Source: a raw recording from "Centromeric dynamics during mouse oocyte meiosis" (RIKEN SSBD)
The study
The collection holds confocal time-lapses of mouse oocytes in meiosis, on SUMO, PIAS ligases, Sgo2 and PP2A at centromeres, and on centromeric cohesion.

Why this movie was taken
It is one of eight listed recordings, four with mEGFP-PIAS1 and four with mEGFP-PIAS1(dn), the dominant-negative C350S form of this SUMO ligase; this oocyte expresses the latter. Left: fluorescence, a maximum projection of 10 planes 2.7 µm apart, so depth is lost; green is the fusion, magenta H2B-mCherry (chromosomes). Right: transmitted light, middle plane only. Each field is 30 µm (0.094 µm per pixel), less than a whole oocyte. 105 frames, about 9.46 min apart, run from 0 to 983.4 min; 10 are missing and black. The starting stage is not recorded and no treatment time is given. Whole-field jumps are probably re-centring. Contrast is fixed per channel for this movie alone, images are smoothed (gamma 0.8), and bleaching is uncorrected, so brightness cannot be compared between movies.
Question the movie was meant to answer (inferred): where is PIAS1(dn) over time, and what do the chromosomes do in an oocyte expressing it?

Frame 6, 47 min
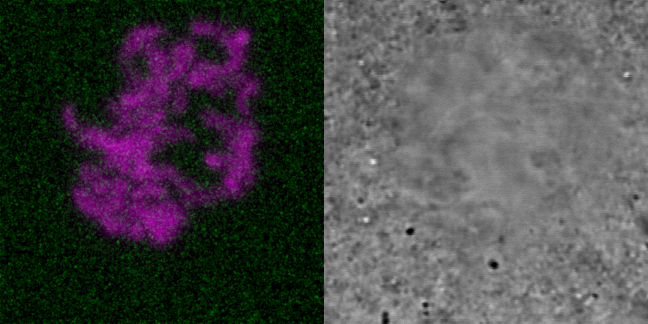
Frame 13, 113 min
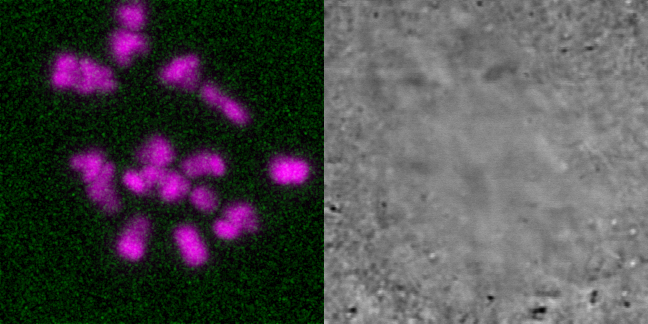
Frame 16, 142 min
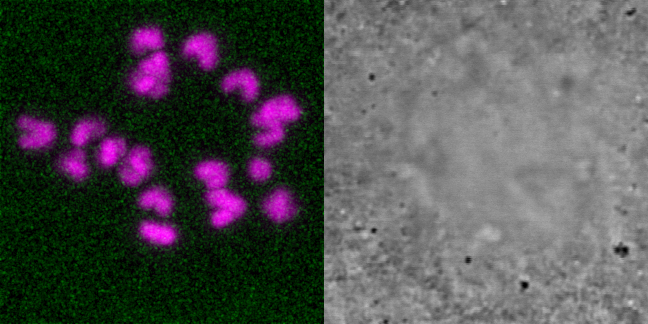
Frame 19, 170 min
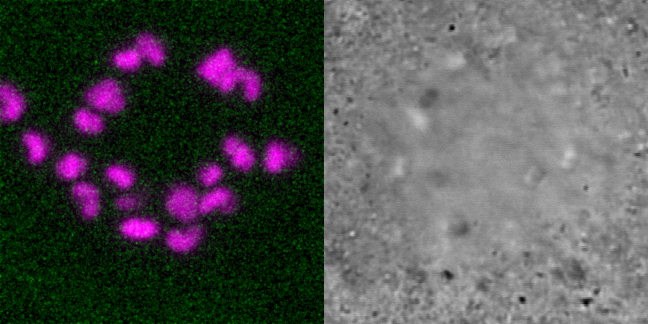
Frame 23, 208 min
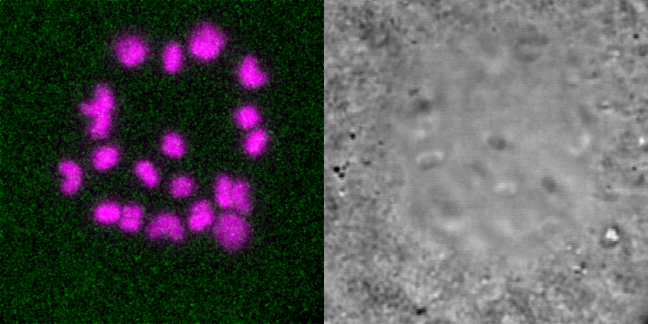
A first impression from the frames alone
PIAS1(dn) shows no visible chromosomal or centromeric enrichment at any stage after envelope breakdown. Seen: the PIAS1(dn) signal is nuclear at 0-19 min and weaker over the nucleolus, then a diffuse haze with no foci on bivalents or dyads. The earlier measurement gives a chromosome-to-surroundings ratio of 0.9-1.1. Sibling wild-type recordings described in the notes gain strong foci after about 510 min. Established: in other cells C350S inactivates the ligase but spares partner binding, so loss of localisation is not the simplest expectation. Inference: retention on chromosomes may need the intact catalytic fold, SUMO transfer or self-SUMOylation, or binding sites may be saturated at this dose. Part of this is the intended comparison; the mechanism is the open point.

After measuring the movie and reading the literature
Mutant PIAS1 not seen gathering on egg chromosomes
In all three mouse eggs examined that carried an active-site mutant of the SUMO enzyme PIAS1, no build-up was seen on chromosomes after the nucleus opened, whereas the normal enzyme built up on chromosomes in all three eggs examined, as bright spots in two of them.

First, what is not tested: the record has no SUMO marker, SUMO-binding mutant, inhibitor, single planes or dose series, so it cannot say why the mutant is diffuse.

What is seen is a clear contrast. PIAS1 is a SUMO ligase that works near centromeres. After the nuclear envelope breaks down, its C350S form is not enriched on chromosomes in 3 of 3 oocytes opened: main 0.96-0.99 of nearby cytoplasm to frame 75, siblings 0.89-1.04, with no focus score above 1.01. The wild-type form is enriched in 3 of 3, reaching ratios of 1.7-2.2. In the main movie the egg's own chromosomes leave the field near frame 70, so its evidence stops there; the siblings extend it to metaphase II.

The first reader's statement about wild type is too strong. One oocyte forms foci in meiosis I, one shows a haze and then foci after anaphase I, and one keeps a coat with no discrete foci until about frame 90.

Could the images mislead? Added spots as bright as cytoplasm are detected; those below about half are not. Maximum projection lifts the background and can hide weak enrichment, but wild type passes through the same projection.

Dose is only partly controlled. A pixel-noise proxy makes the main movie similar to wild-type L14 in metaphase I (2.6-3.0 and 2.1-3.1), with ratios 0.97-0.99 and 1.39-1.43. This shows loss of the coat, not of foci, because L14 had none then. After anaphase the main movie and wild-type L2 are close (5.8 and 6.95), with ratios 0.956 and 2.09. Other pairs are not matched, and the wild type is usually higher.

Before envelope breakdown the mutant looks smoother than wild type, but one of three mutants shows some overlap with H2B (ratio 1.08-1.10, raw correlation 0.30-0.35), and its nuclei are far brighter. I treat that difference as a lead.

The reading I favour, at about 50%, is that active PIAS1 makes SUMO sites on which it docks. A damaged domain is the main rival. The nearest paper opened, PMC4907222, found that inactive C351A PIAS1 keeps its place at PML bodies through its SUMO-binding motif: loss of ligase activity alone need not displace PIAS1.

The comparison is probably figure S2C of Ding et al. 2018 (inferred from the file name; citation), which I could not read. The observation is best credited to its authors. My additions are a detection limit, two rough dose matches and a correction about the wild-type pattern.

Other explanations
1. Damaged SP-RING fold or lost UBC9 binding removes direct docking, without SUMO feedback: about 25%. Against: C351A PIAS1 localises in human cells, though with alanine and at another site.

2. Dose difference: about 10%. Sites saturated by excess DN is unlikely after envelope breakdown, where DN cytoplasm is matched or lower and saturated sites would still show bound signal. Too little DN is partly open: L1 and L2 have a higher proxy in metaphase I. Only two pairs are close: main with WT L14 at frames 40-56 (ratio 0.97-0.99 against 1.39-1.43), and main with WT L2 around frames 63-75 (5.8 and 6.95; main 0.956 at frames 63-68, WT 2.09). The first pair shows loss of the coat, not of foci, because L14 had no foci then. DN nuclei before breakdown are several-fold brighter than WT (proxy 28-35 against 1-6.5), so a masked bound pool is possible there.

3. Weak foci hidden by noise or projection: about 5% for WT-strength foci; open for spots below about 0.5x cytoplasm.

4. WT foci are an overexpression or aggregation effect of active ligase: about 10%. For: they become fibrous between chromosomes in L1; L1 and L14 show no clear division in sampled frames while the DN oocytes divide. Not tested.

5. mCherry bleed-through inflates WT. It may explain the early WT ratios (1.32, 1.32, 1.71 at frames 12-20, almost no green). Treating all L14 early excess (0.0088) as bleed-through still leaves 1.29-1.35 at frames 41-56 (arithmetic on), and the excess later grows about 20-fold.

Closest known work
Nearest opened: PMC4907222 (passages). Inactive C351A human PIAS1 keeps PML-body and viral-genome-site localisation; an added SIM mutation abolishes it. Same: tagged ligase-inactive PIAS1. Differs: opposite outcome, interphase somatic nuclei, alanine.

PMC5222697 (passages opened): C. elegans oocyte PIAS (GEI-17) sits in the mid-bivalent ring, self-SUMOylates and has SIMs in a SUMO network. Differs: no catalytic-mutant localisation in the passages read.

PMC3474960 (review, passages opened): PIASy reaches kinetochores by its N-terminus through Rod/Zw10; GFP-PIAS3 at prometaphase kinetochores. Differs: other PIAS members.

PMC12436617 (passages opened): cites Ding 2018 for PIAS/SUMO in cohesion maintenance after anaphase I, targets unknown.

PMC11496499 (passages opened): Aurora B SUMO-site mutants lose chromosomal recruitment in mouse oocytes; different protein.

PMC3334497 (not opened, abstract): PIAS1 acts on GATA4 independently of ligase activity.

Left as new, if the unread source does not report it: detection limit, rough dose match, and a possible difference before envelope breakdown.

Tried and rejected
A wide 6-25 px ring gave L18 ratios up to 1.26 by crossing the oocyte edge and polar body; a narrower ring, restricted to pixels above half the median green, gave 0.90-1.04. The choice of ring therefore matters.

Projection: a maximum over 10 noisy planes lifts the cytoplasm and pulls weak enrichment toward 1, so it could create part of the DN absence. It cannot by itself create the DN/WT difference, because WT L14 under the same projection and a similar noise proxy reads 1.39-1.43. Weak single-plane foci remain untested. Smoothing and the 99th percentile were covered by injection, with idealised spots.

The noise proxy assumes equal detector settings and smoothing, and display clipping can bias it.

The claim that the DN/WT difference 'predates' envelope breakdown is withdrawn as a firm result. Fine-scale green/H2B correlation is -0.11 to 0.03 in DN and 0.31-0.50 in WT, but L18 has raw correlation 0.30-0.35 and ratio 1.08-1.10, DN nuclei are far brighter, and H2B noise and green-to-red crosstalk were not tested.

The late green patch at the oocyte/polar-body junction in the main movie lies off the chromosomes and was not analysed. Saturation at most 0.8% of pixels in the frames sampled, early frames only.

